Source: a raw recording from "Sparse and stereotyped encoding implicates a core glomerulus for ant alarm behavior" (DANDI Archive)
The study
The authors image odour-evoked calcium signals in the antennal lobe, the brain's first smell centre, of living clonal raider ants (Ooceraea biroi). They ask how alarm pheromones are represented across its glomeruli and how alike this is between individuals. Alarm pheromones, general odorants and a paraffin oil control were tested.

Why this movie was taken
It is one of many trials, from the unilateral alarm pheromone set, not chosen for what it shows. A worker 98-104 days into adulthood received 0.75% 4-methyl-3-hexanol, an alarm pheromone, from 2.3 to 7.3 s. Olfactory sensory neurons express GCaMP6s (ObirOrco-QF2, 15xQUAS-GCaMP6s), which brightens as calcium rises. Two-photon volumes of the right lobe, 0.83 per second; 40 frames, 0 to 47.18 s. Up is lateral, right anterior, though the picture may be rotated or mirrored; 0.385 µm per pixel. Left: fluorescence, dim planes brightened. Right: rise over the first two volumes, black 0% or less to white +179%; falls are not shown. Both are maximum projections of 8 planes, 15 µm apart (35-140 µm deep), so depth is lost and activity between planes can be missed. Sideways shifts were corrected, but not bleaching; movement or depth drift can cause speckle, patches or bright edges at right.

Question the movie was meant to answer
Does calcium in the antennal lobe change when this odour is given, and if so where, when and for how long?

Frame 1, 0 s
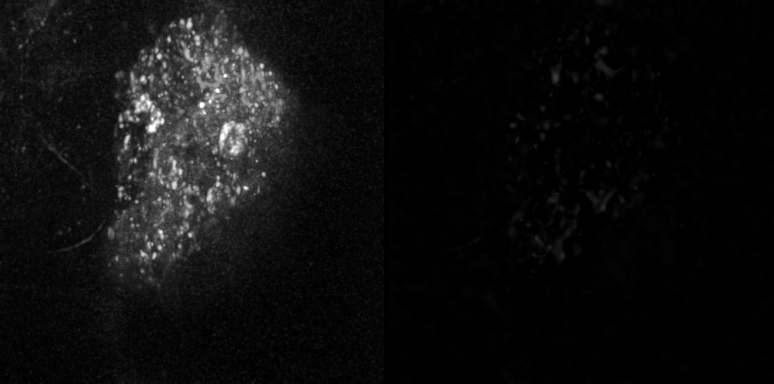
The system is the first relay of smell in the ant brain. Olfactory sensory neurons in the antenna send axons into the antennal lobe, where they converge on glomeruli, knots of neuropil in which they synapse onto projection neurons and local interneurons. In insects generally, each glomerulus collects axons from neurons sharing a receptor. Odorants open receptor-Orco channels, the neurons fire, and calcium enters their terminals. Only the sensory neurons carry GCaMP6s here, so the signal reports input to the lobe, not its output. The experiment asks which of this ant's roughly 500 glomeruli an alarm pheromone recruits, and for how long.

No odour has arrived yet, so the lobe is at rest. Its sensory axons already fill the lobe with GCaMP fluorescence, because the indicator is visible at resting calcium; this outlines anatomy rather than activity. The densest spots are probably clustered terminals or accumulated indicator, and one ring-like structure near the anterior edge may be a glomerulus rimmed by axons. The rise map is almost black, with only faint scattered flecks. Since this volume is itself part of the baseline, those flecks fit small movements or minor spontaneous fluctuations, and no glomerulus stands out as active.

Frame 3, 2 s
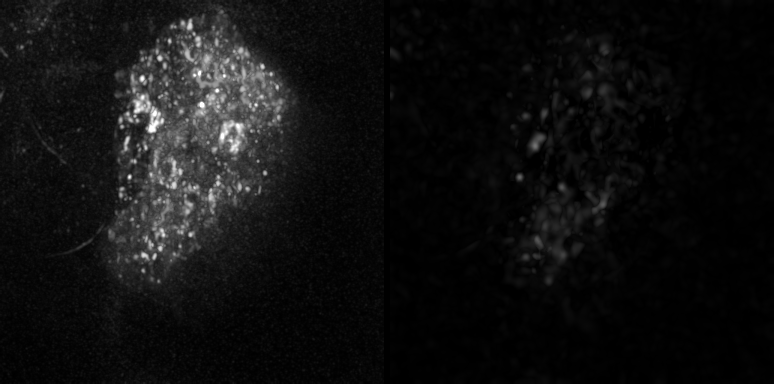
The lobe is just meeting the odour: this volume was collected around odour onset, so the first sensory spikes could already be reaching the axon terminals. No clear glomerular response has emerged yet. A low rise now covers much of the lobe, strongest in one small patch beside the dense posterior cluster and as a diffuse haze medially. One second earlier the sensory terminals showed only baseline flecks.

If 4-methyl-3-hexanol had begun opening its receptor channels, calcium should build up in a few compact glomeruli and persist. The posterior patch could be such a start, but the broad, mottled pattern fits the tissue shifting slightly in depth at least as well: fibres outside the lobe have changed position, and a ring-like outline in mid-lobe, clear a second ago, has faded. GCaMP6s also rises slowly, so weak early input would look faint. Whether the patch grows in place will help separate input from movement.

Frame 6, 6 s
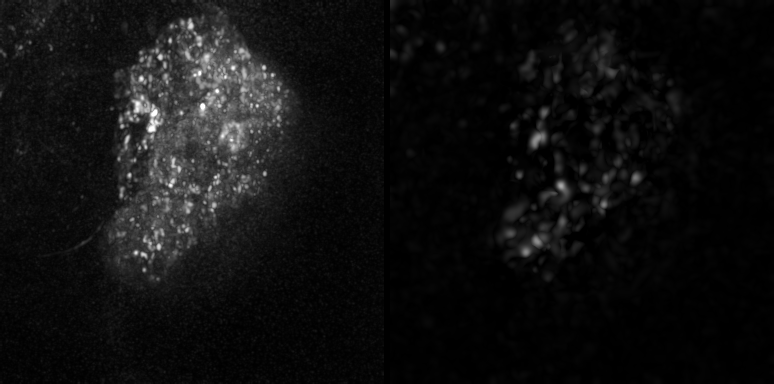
Odour is being delivered to the antenna, and some sensory terminals may be taking up calcium, but no glomerulus is unmistakably active. The best candidates are a compact spot in the posterior mid-lobe and two near the medial end, which rose by 4 s and have held their places since. A weaker spot farther anterior has strengthened step by step. Persistence in place during the pulse is what sustained receptor firing should produce, since continued spiking keeps calcium entering the terminals. In companion work on this ant with a similar 5 s pulse, however, the first five volumes served as baseline because responses were not usually detectable yet (PMC11265976), so rises by 4 s would be early for odour input.

Movement still competes with that reading. The mid-lobe ring has lost its outline and the anterior one has dimmed, while speckle has spread across the lobe, as expected if tissue is drifting in depth. Broader medial patches appeared, weakened and returned, which fits shifting tissue better than steady input. The posterior patch has grown gradually since onset, from about 40% to about 70%, but it lies beside the dense axon cluster, where small shifts matter most. The persistent spots are much smaller than the anterior ring, so they may be bright axon clusters moving into a plane. A fall after odour offset would favour calcium.

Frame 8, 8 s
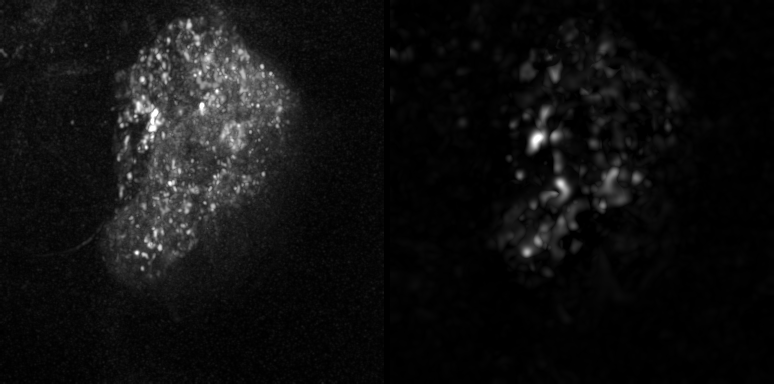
The odour pulse has just ended, yet the lobe's apparent calcium rise has increased rather than fallen, and its first glomerulus-like patch has appeared. This broad patch at the anteromedial margin, below the anterior ring, climbs from about 9% to 37% in one volume and is close to the ring's size. The posterior patch, nearly steady late in the pulse, about doubles, and the posterior mid-lobe spot strengthens into a crescent.

Real input could well peak this late. Odour takes time to reach the antenna and GCaMP6s lags behind it; companion work took volumes 9-14, after the pulse, as the peak of the response (PMC11265976). In a repeat trial of this ant with the same odour, a patch of the same shape rose at the same place from about 7 s, and in another ant the strongest rise was in this part of the lobe. The anteromedial patch is therefore probably pheromone input.

The posterior patch and crescent are less convincing. A step at separate sites after flat signals also suits a tissue shift: the anterior ring was crisp at 7 s and has blurred again, fibres outside the lobe have changed, and neither site rose in this way in the repeat trial. Smooth decay in place would now favour calcium; an abrupt reversal would favour movement.

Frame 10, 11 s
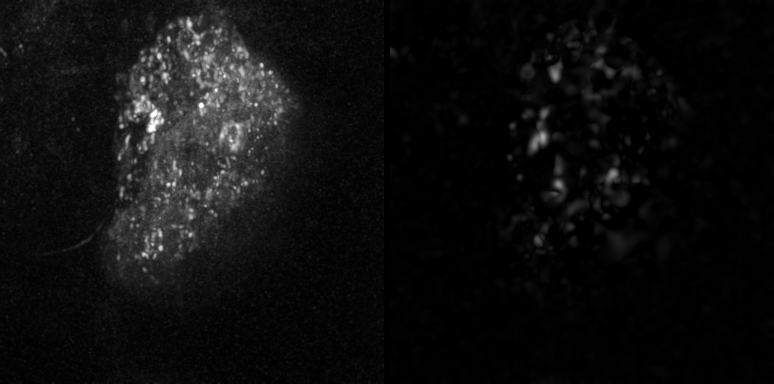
The lobe is returning toward its pre-odour state, and much of the fall looks more like tissue moving back than calcium clearing from terminals. The posterior patch stayed bright at 10 s, over 2 s after the odour ended, then dropped by half within one volume and split into two lobes. The medial spots weakened and changed arrangement in that same step, just as the anterior ring, blurred at 8 and 10 s, became crisp again. GCaMP6s can dim appreciably in a second, but a fading response should keep its shape and would not refocus a neighbouring structure.

The anteromedial patch behaves differently: it weakened from about 37% to 29% by 10 s while the posterior patch held, and is now near 20%, a thin hook with a faint body below it. That stepwise decline, out of step with the posterior patch, is what calcium being pumped out after weak input would give, though the shared movement may be shaping it too. The posterior and mid-lobe sites remain above baseline with the ring sharp, so either residual calcium or a lasting small displacement persists there.

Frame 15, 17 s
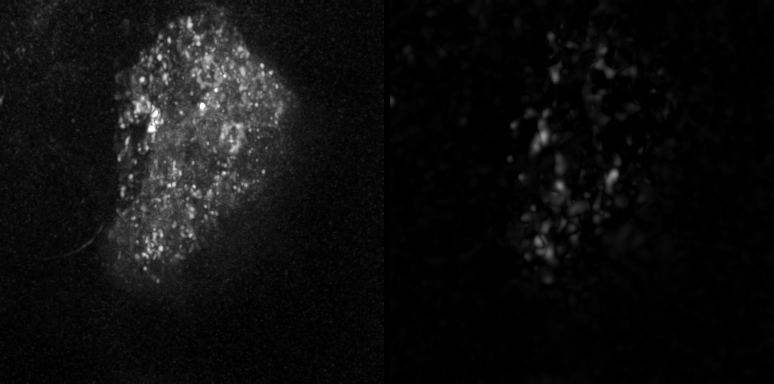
The anteromedial patch returns at 13 s, about 6 s after odour offset, with the hook and body it had at 8 s, while most other sites follow the tissue. It sank to about 16% at 12 s, climbed to 31% at 13 s and was nearly gone by 15 s, leaving a compact spot. The lobe lay differently at 8 s, with the mid-lobe ring blurred, and at 13 s, with that ring distinct; the ring is just as distinct at 15 s without the patch. One alternating position therefore cannot explain it. The same hook and body also lasted to about 13 s in the repeat trial of this ant, so pheromone input to one anteromedial glomerulus is the likeliest reading. Its uneven course and abrupt end are faster than GCaMP6s decay alone would suggest, so movement probably distorts it.

Elsewhere the apparent signal climbs, collapses and climbs again with no new stimulus: the medial-end spots brighten at 13 s, fade by 15 s, and are back with the mid-lobe crescent by 17 s. The mid-lobe ring is distinct from 13 to 16 s and faint again at 17 s, while the posterior patch alternates between two-lobed and fused shapes. Tissue probably shifts back and forth between similar positions, perhaps through muscle or fluid movement.

The posterior patch and the compact anteromedial spot barely decline after 15 s; a small lasting displacement fits such a plateau better than prolonged calcium.

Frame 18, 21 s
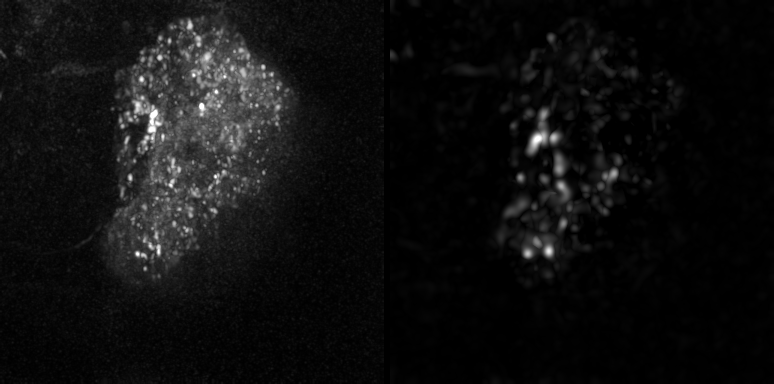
The lobe is most likely moving between two positions rather than responding again. The apparent rise strengthens at 18 s, falls at 19 s, then returns stronger at 21 s, about 13 s after the odour ended. The posterior patch now exceeds its 17 s level, and a small neighbour, the mid-lobe crescent and the medial spots brighten with it.

Other structures change in step: the anterior ring and a fibre posteromedial to the lobe are clearer at 17 and 19 s and fainter at 18 and 21 s, when a streak outside the lobe also appears. Receptor firing would not bring a fibre and a streak outside the lobe in and out of view, but tissue displacement would. Muscle contraction or haemolymph pumping could drive it, perhaps faster than these volumes can resolve.

The compact anteromedial spot differs somewhat, staying raised in both positions, though weaker at 19 s. That argues against the alternating shift as its only cause, but its lack of decay still fits a lasting displacement better than calcium clearing; a small lasting rise also appears there when this ant smells isopropanol.

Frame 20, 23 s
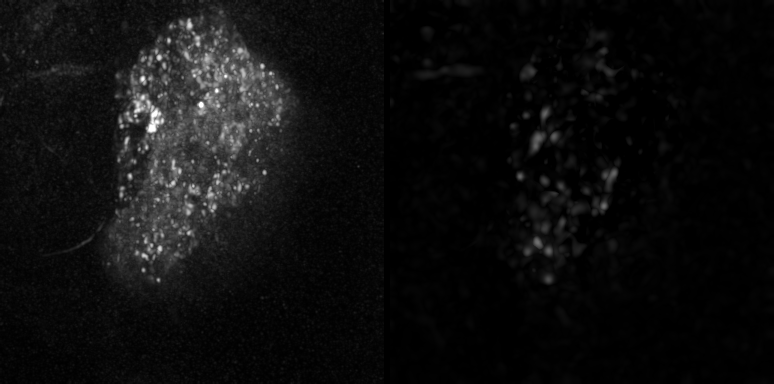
The lobe has dropped back from its high-signal position, and the way it did so again looks more like displaced tissue than calcium leaving terminals. The apparent rise held or grew slightly at 22 s, then collapsed by 23 s: the mid-lobe crescent almost disappeared, while the posterior patch and medial spots fell to a dim remainder. Terminals in separate regions would have to stop firing and clear calcium together, more than 15 s after the odour. Meanwhile, the dense posterior axon cluster broadened and the fibre posteromedial to the lobe sharpened, as expected if different tissue entered the planes.

The compact anteromedial spot survives but has stretched into a band with a separate spot below it, so it is less independent of the shift than I suggested at 21 s. The streak outside the lobe also persists through this fall, so, contrary to that note, it does not simply follow the two positions; a slower drift may be superimposed.

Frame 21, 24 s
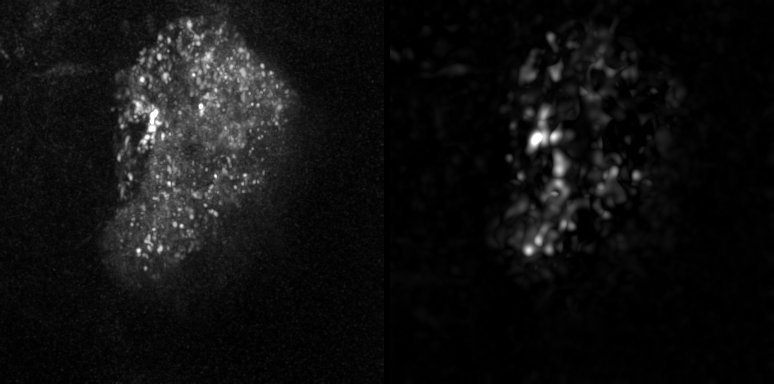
The lobe has jumped back to its high-signal state within about a second, some 17 s after the odour ended, most likely because tissue moved again. The posterior patch rises from a dim remainder to the strongest signal in the lobe. Its small neighbour, the mid-lobe crescent and the medial spots brighten with it, and an elongated patch now links this group into a column.

GCaMP6s could rise this fast if many sensory neurons fired together, but firing would not explain the other changes. The fibre posteromedial to the lobe fades almost completely, the dense posterior axon cluster narrows, and the anteromedial band gives way to a diffuse patch with separate spots. The crescent now curls around a dark centre, as a displaced structure might.

The streak outside the lobe weakens now, though it appeared with the 21 s rise, so two fixed positions are too simple: the tissue probably takes varying positions.

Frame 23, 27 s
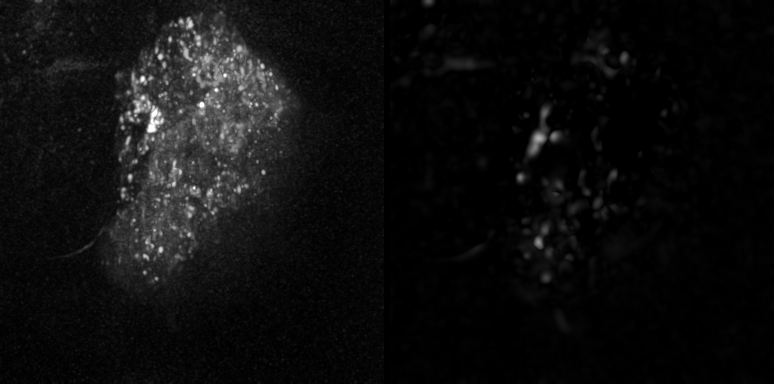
The lobe has left its high-signal position again, nearly 20 s after the odour ended, and displaced tissue still explains this better than terminals clearing calcium. The raised state held through 25 s, when a diffuse patch also appeared in the lateral lobe, then collapsed by 27 s. The elongated mid-lobe patch vanished, and the crescent and medial spots shrank to faint remnants. GCaMP6s in active terminals would usually dim more gradually and keep its pattern.

As at 23 s, the dense posterior axon cluster broadens while the fibre posteromedial to the lobe sharpens. That fibre now registers as a rise itself, as does the streak outside the lobe, showing that structures outside the glomeruli can mimic a response by moving into view. The streak brightens during a fall this time, which further separates it from the lobe's alternation.

The posterior patch and its neighbour remain raised but dimmer, so residual calcium there is possible, though a lasting displacement is likelier.

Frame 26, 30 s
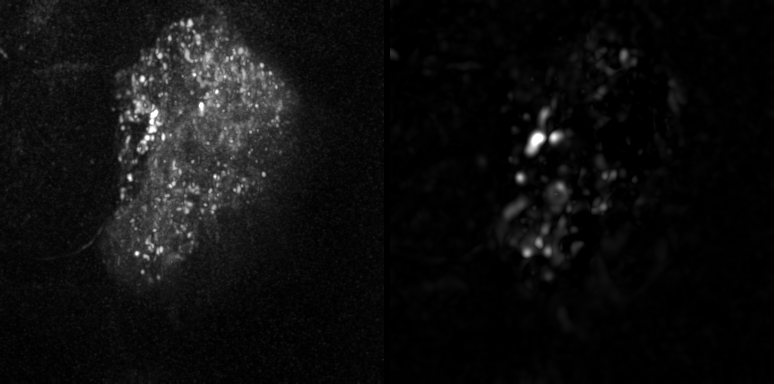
The lobe climbs back into its high-signal state, now about 23 s after the odour ended, again most likely through tissue movement. The rise dips further at 28 s, then builds over two volumes: the posterior patch and its neighbour brighten strongly, the medial spots recover, and an elongated patch appears near the posteromedial margin at 30 s. The fibre outside the lobe, clear through the dip, begins to fade at 30 s, which sensory firing would not cause.

At the crescent's site, a round, glomerulus-like disc with a darker centre now stands out. A glomerulus filling with calcium could look like this, but the disc disappears at 28 s, when the neighbouring mid-lobe ring is clear, and returns as that ring fades. One structure replacing another in the imaged planes explains this better. The streak beyond the lobe is at its clearest at 28 s and fades as the lobe climbs. It had first appeared with a climb, so it does not simply mirror the lobe's swings, consistent with a separate, slower drift.

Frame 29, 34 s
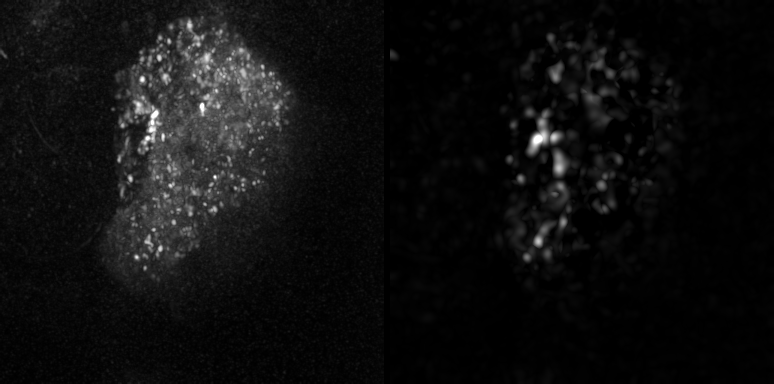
The lobe keeps much of its raised signal for about four seconds and then adds a more widespread rise, nearly 27 s after the odour ended. The posterior patch, its neighbour and the dark-centred disc all hold their places, although the patch dims by about a third at 31 s and recovers by 33 s. At 34 s an elongated patch appears between neighbour and disc, much like the column at 24 s, while mottled rises spread through the lateral lobe, where a diffuse patch had begun by 33 s.

Sustained firing could keep terminals bright, but new rises scattered across the lobe in one volume, so long after the pulse, look more like another tissue displacement. The fibre outside the lobe fades, returns at 33 s and fades again, so tissue is still moving.

The disc persists through those fibre changes, so it is less tightly coupled to that motion than my last note implied. Its steadiness cannot separate prolonged calcium from a glomerulus-like structure held in a displaced position.

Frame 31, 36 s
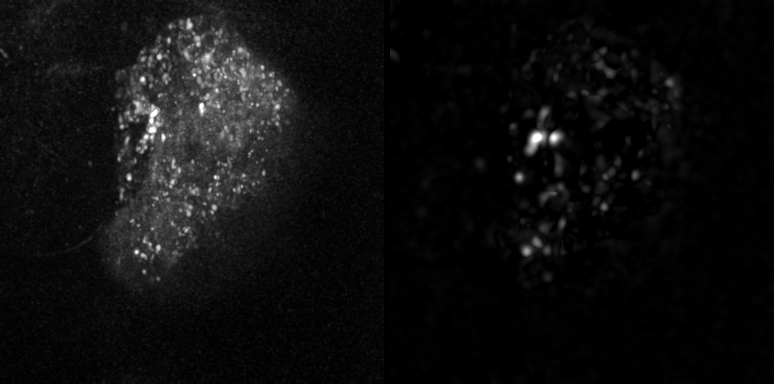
The lobe splits in behaviour nearly 29 s after the odour ended: its widespread rise collapses while two posterior sites stay strong. The lateral mottling, the elongated mid-lobe patch and the dark-centred disc hold through 35 s, then within one volume the mottling fades, the elongated patch dims to a remnant and the disc breaks into a faint arc. Tissue shifting again explains such a simultaneous loss better than separate terminals all clearing calcium, and the fibre posteromedial to the lobe reappears in the same step.

The posterior patch, however, stays bright and its small neighbour strengthens over both volumes, whereas at 23 and 27 s the patch dimmed when that fibre sharpened. Spontaneous or prolonged sensory firing could sustain them, but a different displacement could too, since these sites adjoin the dense axon cluster, where small shifts give large changes. The disc's breakup weakens my 34 s suggestion that it was largely independent of the motion.

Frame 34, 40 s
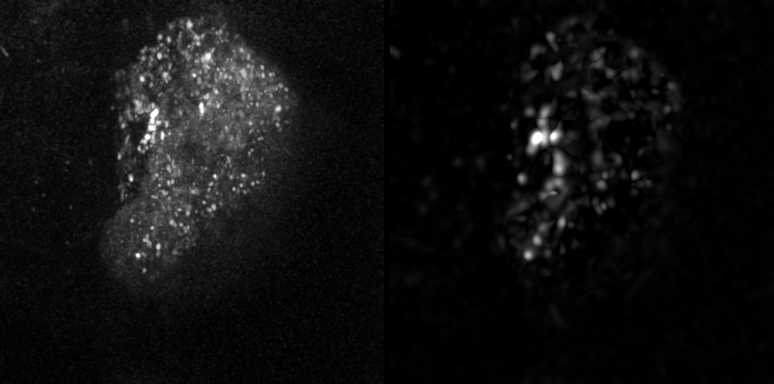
The lobe regains its widespread high-signal state, now about 33 s after the odour ended, and tissue movement remains the likeliest cause. By 38 s the dark-centred disc has re-formed, the elongated mid-lobe patch has brightened, and mottling has returned through the lateral lobe as the fibre outside it fades. The disc and elongated patch weaken at 39 s and recover at 40 s, when faint rises also spread across the medial lobe.

Sensory terminals filling with calcium should make the lobe itself brighter, yet its fluorescence shows no matching overall increase. A scattered rise without that gain suits bright axon clusters changing position, probably with slow drift beneath the faster shifts.

The posterior patch stays strong throughout while its neighbour shrinks and grows a spur, so the two are less tightly paired than they seemed at 36 s. Prolonged calcium in the patch is possible, but lasting displacement beside the dense axon cluster explains it more simply.

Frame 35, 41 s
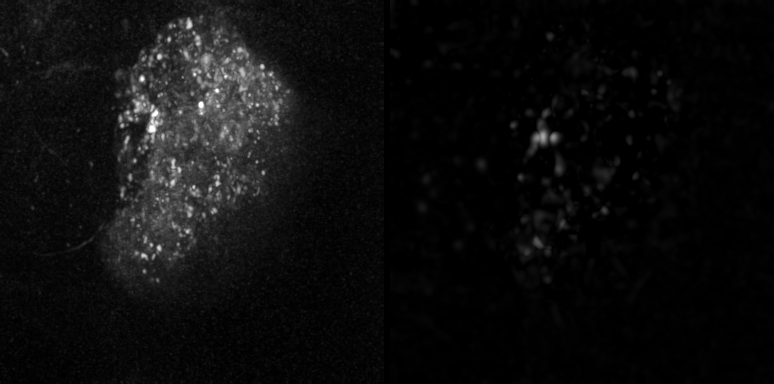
The lobe drops out of its high-signal state within one volume, about 34 s after the odour ended, and tissue returning toward its earlier position explains this better than terminals everywhere clearing calcium at once. The lateral mottling nearly vanishes, the dark-centred disc disappears and the elongated mid-lobe patch dims to a remnant. Meanwhile the fibre posteromedial to the lobe sharpens into a clear curve and the dense posterior axon cluster spreads out, as in the falls at 23 and 27 s.

The fluorescence itself argues the same way: the lobe looks, if anything, fuller and more finely textured while its apparent rise collapses, the opposite of sensory terminals losing calcium together.

The posterior patch also gives way this time. Its brightest part fades and the peak moves to the spot between it and its neighbour, which becomes small and round. Decaying calcium should dim in place, so this weakens the case for prolonged input there.

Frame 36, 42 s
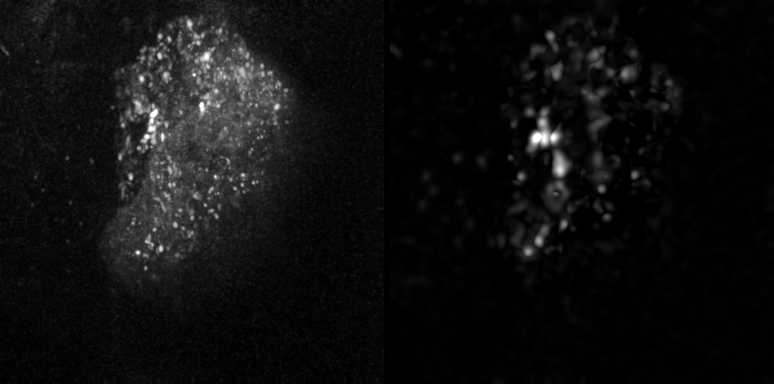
The lobe returns to its high-signal state within about one volume, roughly 35 s after the odour ended, most likely because the tissue has moved back to a position it held before. The posterior patch regains its brightest part in the same place, the elongated mid-lobe patch swells into a strong wedge, the dark-centred disc re-forms, and mottling again fills the lateral lobe. The fibre posteromedial to the lobe vanishes and the dense axon cluster narrows, changes that sensory firing would not cause.

The patch's return suggests that its loss at 41 s was reversible displacement, with no need for calcium to be cleared and then refilled. A synchronous burst of spontaneous firing could brighten terminals this fast, but the lobe's fluorescence again shows no general gain and looks smoother than a second ago.

The posterior patch and the disc's site also brightened at 8 s, so their recurrence without odour further weakens their rise then as evidence of a pheromone response. The anteromedial patch is different: it rose at 8 s but stays dark now.

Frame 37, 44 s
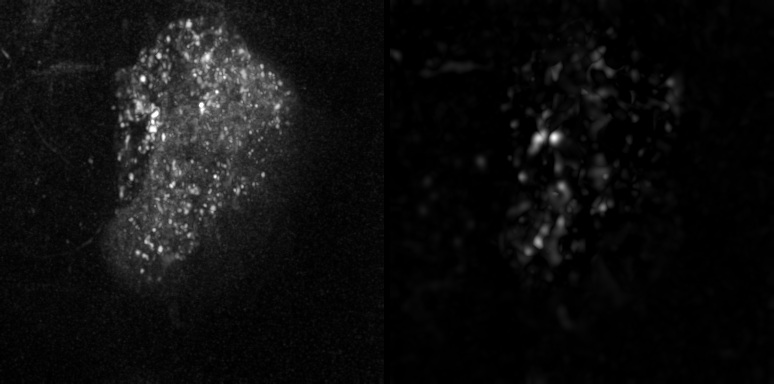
The lobe leaves its high-signal state again, about 36 s after the odour ended, but only partway this time, and displaced tissue remains the likeliest cause. Within about one volume the elongated mid-lobe wedge shrinks to a faint strip, the lateral mottling thins and the posterior patch loses its brightest part. The dark-centred disc opens into a comma instead of vanishing as at 41 s, and the patch's small neighbour stays strong and is now the brightest site. The medial spots also persist, so the tissue probably stopped at an intermediate position.

Structures outside the glomeruli change in the same step: the fibre posteromedial to the lobe faintly returns, the dense posterior axon cluster spreads, and the streak beyond the lobe reappears in both the fluorescence and the rise map. Sensory terminals ceasing to fire would not do that. The neighbour's persistence could reflect local calcium, but it has no link in time to the pheromone pulse.

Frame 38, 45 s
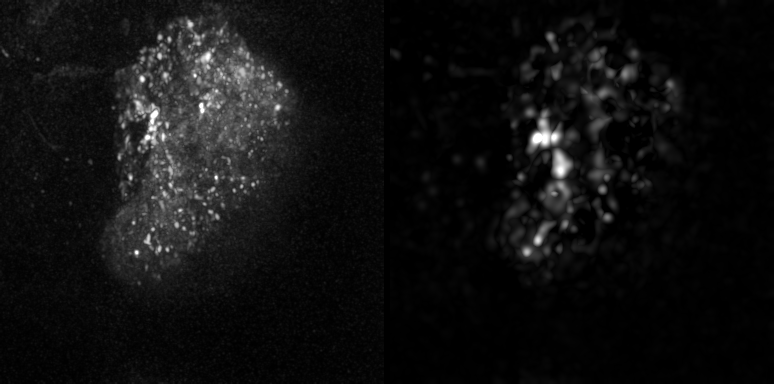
The lobe swings fully back to its high-signal state, nearly 38 s after the odour ended, which supports my reading that at 44 s the tissue had paused at an intermediate position. Within one volume the posterior patch regains its brightest part, the mid-lobe wedge refills from a faint strip, the comma closes into the dark-centred disc and mottling returns laterally. These are the same shapes in the same places as at 42 s, as expected if the same tissue re-enters the planes.

A synchronous burst in the same sensory neurons could also repeat a pattern. But the fibre posteromedial to the lobe fades, the dense posterior axon cluster narrows, and the lobe's fluorescence looks smoother without a clear overall gain. The streak beyond the lobe loses nearly half its apparent rise, too.

The patch's neighbour brightens only by about a fifth while the patch gains far more, so the neighbour stayed largely in view at 44 s; its strength then needs no local burst of calcium.

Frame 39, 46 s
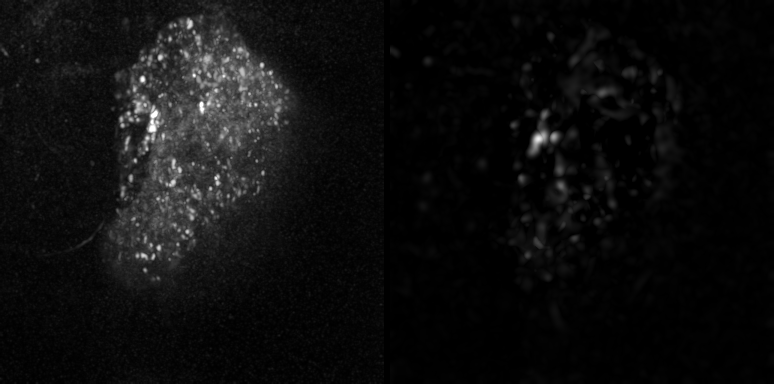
The lobe falls out of its high-signal state once more, nearly 39 s after the odour ended, and displaced tissue still explains this better than calcium clearing. Within about one volume the mid-lobe wedge narrows to a faint strip, the dark-centred disc breaks into a dim arc, and the lateral mottling and medial spots fade. The fibre posteromedial to the lobe reappears as a clear curve and the dense posterior axon cluster broadens, while the lobe looks more finely textured without any general dimming, unlike terminals emptying of calcium together.

The posterior patch loses its brightest part but keeps an elongated remnant, and its neighbour persists as a dimmer, round spot. A thin, ring-like outline also emerges in the lateral lobe, more like a shifted boundary than a filling glomerulus.

With these swings continuing so late, the sites that follow them show no odour-locked response. The anteromedial patch seen at 8-13 s does not follow them and is dark here too, so it remains the one candidate for pheromone input.

